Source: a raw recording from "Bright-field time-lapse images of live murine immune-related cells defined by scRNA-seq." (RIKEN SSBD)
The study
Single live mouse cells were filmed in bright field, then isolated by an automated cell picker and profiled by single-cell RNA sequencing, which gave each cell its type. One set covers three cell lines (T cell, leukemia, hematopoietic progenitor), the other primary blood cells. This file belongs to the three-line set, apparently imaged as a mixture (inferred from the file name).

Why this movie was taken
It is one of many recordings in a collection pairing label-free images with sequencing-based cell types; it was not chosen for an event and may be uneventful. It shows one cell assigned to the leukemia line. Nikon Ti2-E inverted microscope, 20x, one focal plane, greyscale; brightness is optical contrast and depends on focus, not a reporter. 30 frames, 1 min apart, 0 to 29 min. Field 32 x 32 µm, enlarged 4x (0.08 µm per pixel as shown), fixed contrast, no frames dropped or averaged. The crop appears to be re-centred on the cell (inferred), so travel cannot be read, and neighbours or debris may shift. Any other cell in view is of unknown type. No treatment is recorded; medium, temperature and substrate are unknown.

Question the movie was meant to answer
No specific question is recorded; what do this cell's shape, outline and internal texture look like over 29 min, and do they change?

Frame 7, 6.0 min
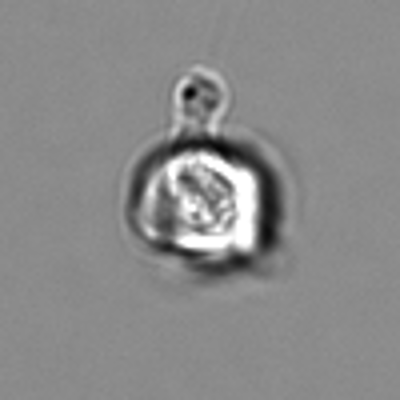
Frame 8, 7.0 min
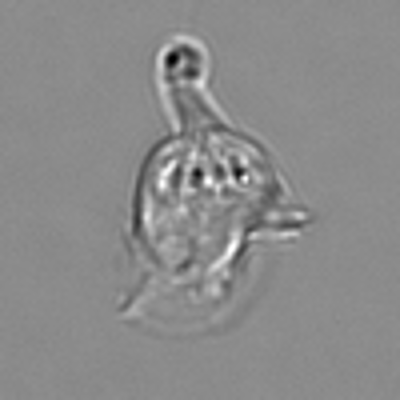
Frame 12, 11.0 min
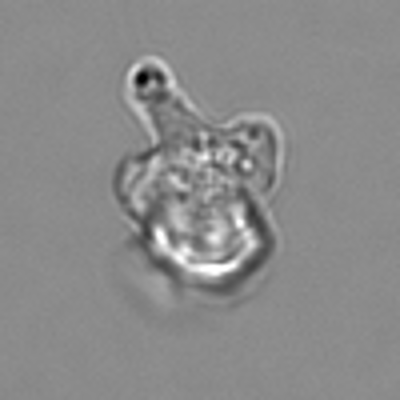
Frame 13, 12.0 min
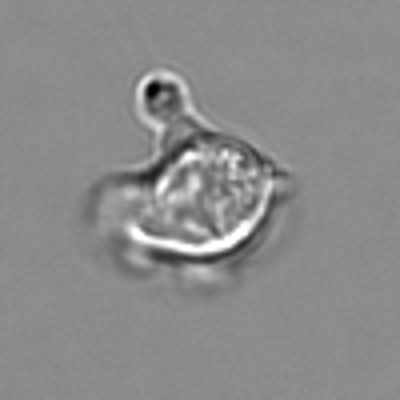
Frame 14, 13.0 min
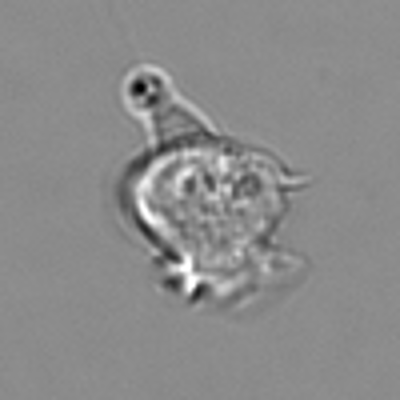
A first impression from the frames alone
A four-step shape sequence runs twice in the same order, then breaks. Seen: the cell rounds (6 min), respreads with a spike on one flank (7), splits into a smooth refractile lobe and a granule-rich flank lobe (8), and merges into one body with a ruffled or veiled end (9). The order returns six minutes later: rounded (12), respread with a flank spike (13), two lobes (14), merged with a veil (15). The smooth and granule-rich lobes lie on the same respective sides of the tail both times. After the rounding at 16 min the order fails: the cell respreads at 17 and rounds again at 18 without a two-lobe stage. Inference: contraction may reset the cortex so that respreading follows a fixed program, as an excitable actin-myosin system could do, instead of shape changing at random. The notes list the roundings and the lobed states but do not join them into one repeated sequence. Two repeats at one-minute sampling cannot establish a cycle.

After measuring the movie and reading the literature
A leukemia cell's repeated shape order stays unproven
One tethered mouse leukemia cell twice passed through a similar order of shapes (rounder, spiky, two-lobed, single again), but the second rounding was weak, the same shapes also occur out of order, and most shuffle tests find repeats as good, so two passages in one cell do not show a fixed program.

The tests that could establish a program, blind scoring in many cells, imaging at seconds, and actin, myosin or Rho reporters, cannot be run on this record. What can be checked is whether the order is there and whether it exceeds chance.

This leukemia cell, held by a narrow tail with a dark granule, changes shape vigorously for half an hour. The first reader saw one order run twice: rounded, respread with a spike, two lobes, one body with a veil. The shapes are real. At 8 and 14 min the body is divided into a smooth rimmed lobe and a granular lobe, on the same sides of the tail, each preceded by a spiked frame and followed by a single ruffled body.

The count is one full and one partial passage in one cell. At 12 min only 12 % of the cell is strongly refractile, against 28 % at 6 min, and the spike is already out. Veils are common. Three of eight roundings lead to lobes two minutes later, where 1.6 would be expected by chance (p = 0.175). Roundings are irregular and refractility shows no six-minute correlation after detrending.

Aligned on the tail granule, the claimed pairing is among the best in the movie, so the reader's eye was good. But it was picked for that. Against the best match in shuffled frames, texture without rotation is borderline for the claimed window (p = 0.058, rerun 0.048), and outline without rotation passes (0.028) but for another window. When the body may turn about the tail, p is 0.12-0.23, and those tests do find planted repeats turned by 15 degrees. Alignment-free features give 0.60, although that test misses loose repeats. The exact order in my own non-blind labels is rare in shuffles (0.4 %), but some order of the four repeats in 10.6 %.

None of five other cells recurs beyond shuffles. One leukemia cell twice goes from rounded to two-lobed, yet two of its four lobed frames follow no rounding; another tailed one rounds without lobing.

Image handling is not the cause: no frames are averaged, duplicated or spliced. The single focal plane matters, because refractile 'rounding' partly reports height and a two-lobed outline could be a tilted body. Re-centred crops hide travel.

The likeliest account is irregular amoeboid motion on a tether whose stable position puts similar shapes on the same sides; this is inference. The nearest paper opened, PMC9090490, quantifies stereotyped shape motifs and 100-s oscillation in T cells. PMC11378911 shows excitable Rho retraction in endothelial cells. The record does not mention the sequence. A loose preference for this order remains possible but unproven.

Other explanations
1. Contraction triggers a preferred respreading path, as an excitable Rho-actomyosin system might (about 12 %). For: borderline aligned match (p = 0.048-0.058 for the claimed window in 1 of 4 variants), order first of 24 in 3 of 4 variants, two round-to-lobed passages in plate6_24. Against: weak rounding at 12 min with the spike already out; lobes follow 3 of 8 roundings (p = 0.175); no recurrence in the rotation-tolerant tests. The needed tests, blind scoring of many cells, 2-5 s imaging and reporters or inhibitors, cannot be run here.
2. A regular oscillator of about 6 min (about 3 %). For: within 5-16 min aligned similarity is mildly raised at lag 6 (mask 0.539, against 0.497 at lag 5 and 0.442 at lag 7). Against: lag-6 refractility autocorrelation -0.01 over the movie; irregular peaks.
3. Focus, height or tilt gives the apparent sequence (about 5 %). One focal plane makes 'rounded' partly a height signal, and a projected two-lobe outline may be a tilted or overlapping body. Against as the whole cause: outlines change and the tail granule stays sharp.
4. Duplicate frames, splices or brightness steps: excluded.

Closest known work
Nearest opened: PMC9090490 (passages read). T cells in 3D matrix show stereotyped shape motifs and, in run mode, oscillate about every 100 s (front widening with uropod retraction, then rearward flow with front extension). Same: a leukocyte with a rear structure and repeating shape order. Differs: quantified, fast 3D imaging. Left as new here: only this particular four-step order in one leukemia cell, unproven. A 100-s rhythm would be barely sampled at 1 min.
PMC11378911 (passages read): excitable Rho drives retraction through ERM proteins then myosin 2 in endothelial cells. Same: the proposed mechanism. Differs: adherent cells with reporters; no such sequence in the passages read.
PMC7380942 (search abstract only): oscillating Rho/Rac waves at front and rear.
PMC10165398 (search abstract only): interphase rounding after partial loss of adhesion.
PMC7010256 (search abstract only): spontaneous polarisation of CLL cells.

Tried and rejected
A distance-transform neck index failed its visible case (0.03 at 8 min) and was dropped. Solidity is a poor lobe score: its minimum, 0.79, is at 7 min because of spikes. Segmentation of plate11_87 picks up neighbours after about frame 21, so only 20 frames were used. Tail-aligned recurrence was run only on this movie. My state labels were not blind. Recurrence tests shuffle single frames, ignoring frame-to-frame correlation.

